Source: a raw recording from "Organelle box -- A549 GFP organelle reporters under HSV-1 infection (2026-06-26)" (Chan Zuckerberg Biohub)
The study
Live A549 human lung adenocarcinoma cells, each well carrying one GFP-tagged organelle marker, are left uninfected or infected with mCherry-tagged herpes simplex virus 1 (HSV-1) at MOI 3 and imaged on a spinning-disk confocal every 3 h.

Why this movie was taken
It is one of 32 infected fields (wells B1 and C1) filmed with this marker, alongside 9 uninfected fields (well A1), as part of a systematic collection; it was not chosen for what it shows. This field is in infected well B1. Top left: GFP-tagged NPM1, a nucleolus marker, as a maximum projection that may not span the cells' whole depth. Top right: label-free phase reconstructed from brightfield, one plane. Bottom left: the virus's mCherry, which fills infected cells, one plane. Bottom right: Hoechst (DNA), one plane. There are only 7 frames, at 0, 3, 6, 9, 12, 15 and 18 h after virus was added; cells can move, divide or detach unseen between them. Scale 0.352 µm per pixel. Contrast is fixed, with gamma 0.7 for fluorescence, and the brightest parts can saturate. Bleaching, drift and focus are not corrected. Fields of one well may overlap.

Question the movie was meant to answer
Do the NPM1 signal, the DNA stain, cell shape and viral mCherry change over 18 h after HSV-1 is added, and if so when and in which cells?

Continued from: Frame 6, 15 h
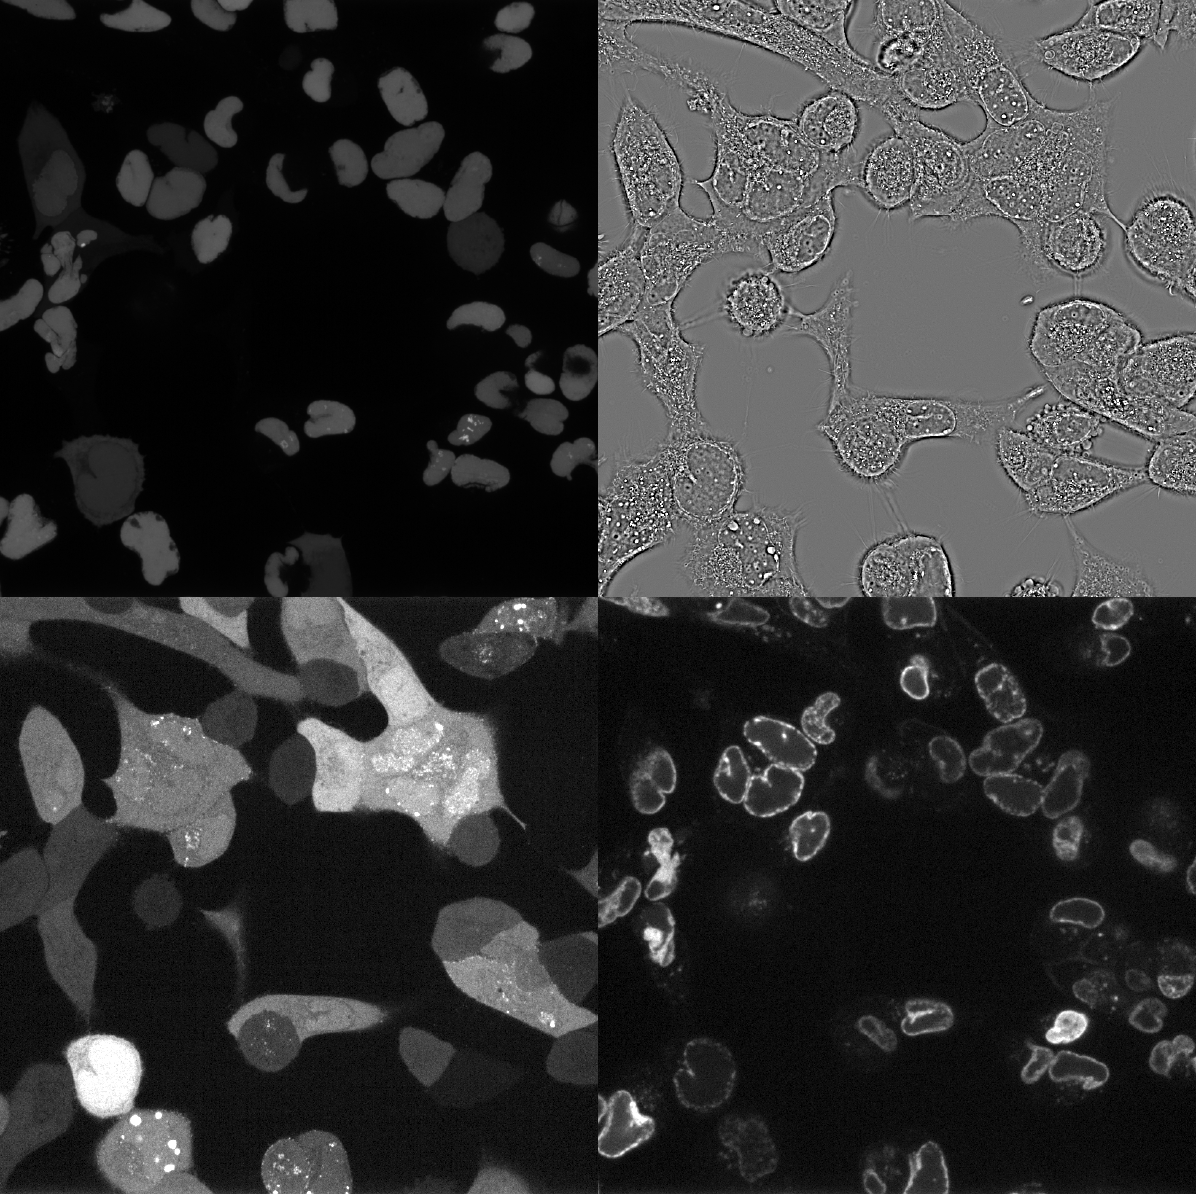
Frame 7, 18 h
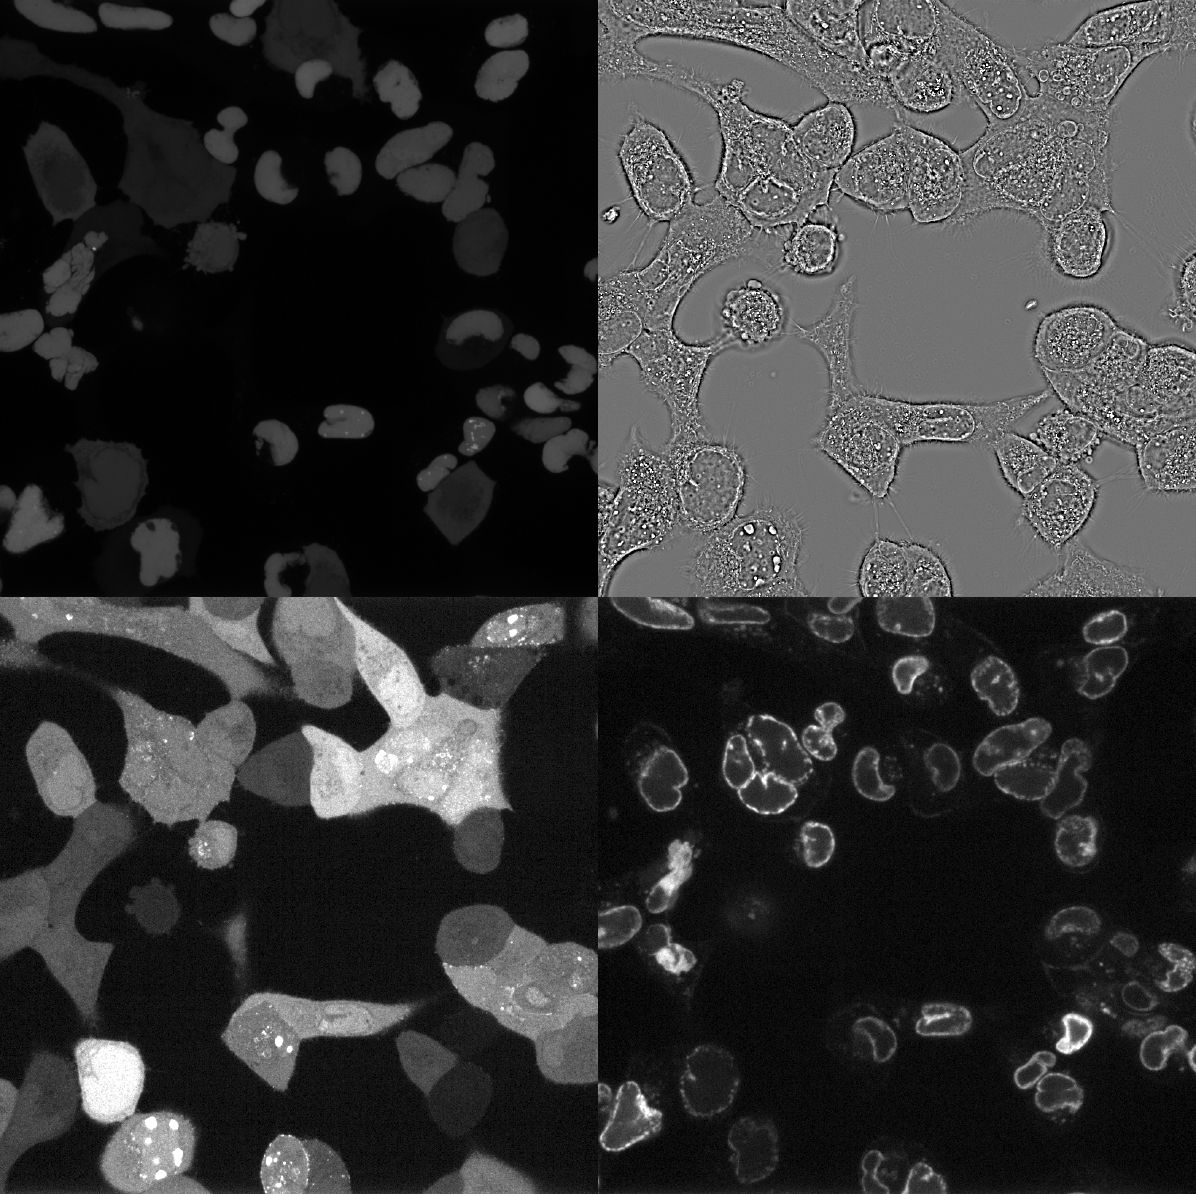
Loss of nuclear NPM1 is now a prominent late step. In the long-tailed multinucleate cell, NPM1 has left all three nuclei for one continuous cytoplasm since 15 h and is now nearly even throughout. Such a coordinated loss shows the nuclei share one cytoplasm and strengthens the case for fusion. The DNA rims persist there, so wholesale nuclear breakup is unlikely; leaky envelopes or altered transport remain possible. In the lens-shaped cell, escape has gone on until cytoplasm exceeds nucleus. The other multinucleate cell, far brighter in mCherry, still holds NPM1 in its nuclei, so reporter level does not set the timing.

A small positive cell just below the long-tailed one has rounded and blebbed with NPM1 throughout. A weakly positive cell beside the bright-DNA nucleus has also released its NPM1. The bright-DNA cell, the last clear holdout, has now turned: weak mCherry fills it and its DNA has drawn into a thick rim around a pale centre. It still keeps some granules, so in this cell margination precedes full NPM1 dispersal.

At the lower edge, mCherry bodies match refractile bodies and NPM1-poor holes, supporting dense assemblies. Similar bodies have grown in a cell near the gap, which has become angular again, so rounding can reverse.

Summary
NPM1 normally concentrates in the nucleolar granular component, where it supports ribosome assembly. Most cells began that way, though some nuclei already had nearly even NPM1 at 0 h. By 3 h many nucleoli had loosened into granules, when mCherry was barely detectable in only two cells, both with rim-weighted DNA. Viral expression was plain at 6 h, very unevenly, and several positive cells had even NPM1 and DNA drawn into a rim around a pale interior, as expected if replication compartments push chromatin outward. Expression spread at 9-12 h, and distinct nucleolar granules were gone from most nuclei by 12-15 h, including weakly positive cells. From 12 h, NPM1 also left the nucleus in a growing subset, while DNA rims often persisted; altered transport or leaky envelopes could explain this. Meanwhile the sheet opened until about 12 h, and many cells narrowed, retracted or rounded, though at least one regained an angular shape. Fusion probably built one multinucleate cell between 6 and 9 h, when separate positive cells gave way to a shared cytoplasm; a second is less certain.

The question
Largely answered. All four readouts change. mCherry is at the detection limit in two cells at 3 h, clear at 6 h and in most cells by 15-18 h. DNA rims begin in those two cells at 3 h and are common by 9 h. NPM1 loosens at 3 h, becomes even in most nuclei by 12-15 h, and turns cytoplasmic in some cells at 12-18 h. Retraction is clear at 6 h in positive and negative cells alike. In two uninfected fields nucleoli stay compact, DNA does not become broadly rimmed, no mCherry appears and the sheet closes its gaps through 18 h, while an infected field in another well repeats the changes. The early loosening and retraction therefore belong to the infected wells, though whether each reporter-negative cell is itself infected is not shown. The best within-field links are nuclei losing granules as mCherry rises at 9 h, and one holdout cell that kept granules while mCherry was unclear, then gained weak mCherry and rimmed DNA at 18 h. The varied starting NPM1 cannot be credited to virus: uninfected cells also differ widely in nucleolar contrast.

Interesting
1. NPM1 leaves the nucleus independently of reporter brightness. At 18 h one multinucleate cell has NPM1 spread through its cytoplasm, while a far brighter one keeps it nuclear. Release may mark a late stage or envelope damage. The mismatch is clear, the cause unknown. Test with lamin staining, an inert nuclear-localised reporter and export inhibition.

2. Dense mCherry bodies appear by 9 h and grow to 18 h, matching refractile bodies and NPM1-poor holes inside the nuclear outline. They could be viral protein assemblies, or aggregates of a tagged viral protein, as some tagged forms of the capsid protein VP26 make in nuclei (PMC3432071); the tag used here is not stated. The correspondence is fairly secure, their identity is not. Test with z-stacks, capsid and tegument staining, and correlative electron microscopy.

3. Several nuclei are crescents by 15-18 h in both NPM1 and DNA. A juxtanuclear viral assembly site or reorganised Golgi might press on them, and one curves around granular cytoplasm with mCherry clusters, but notched nuclei existed earlier and in uninfected cells, so confidence is low. Test by tracking nuclear shape at shorter intervals with Golgi, centrosome and viral glycoprotein markers.

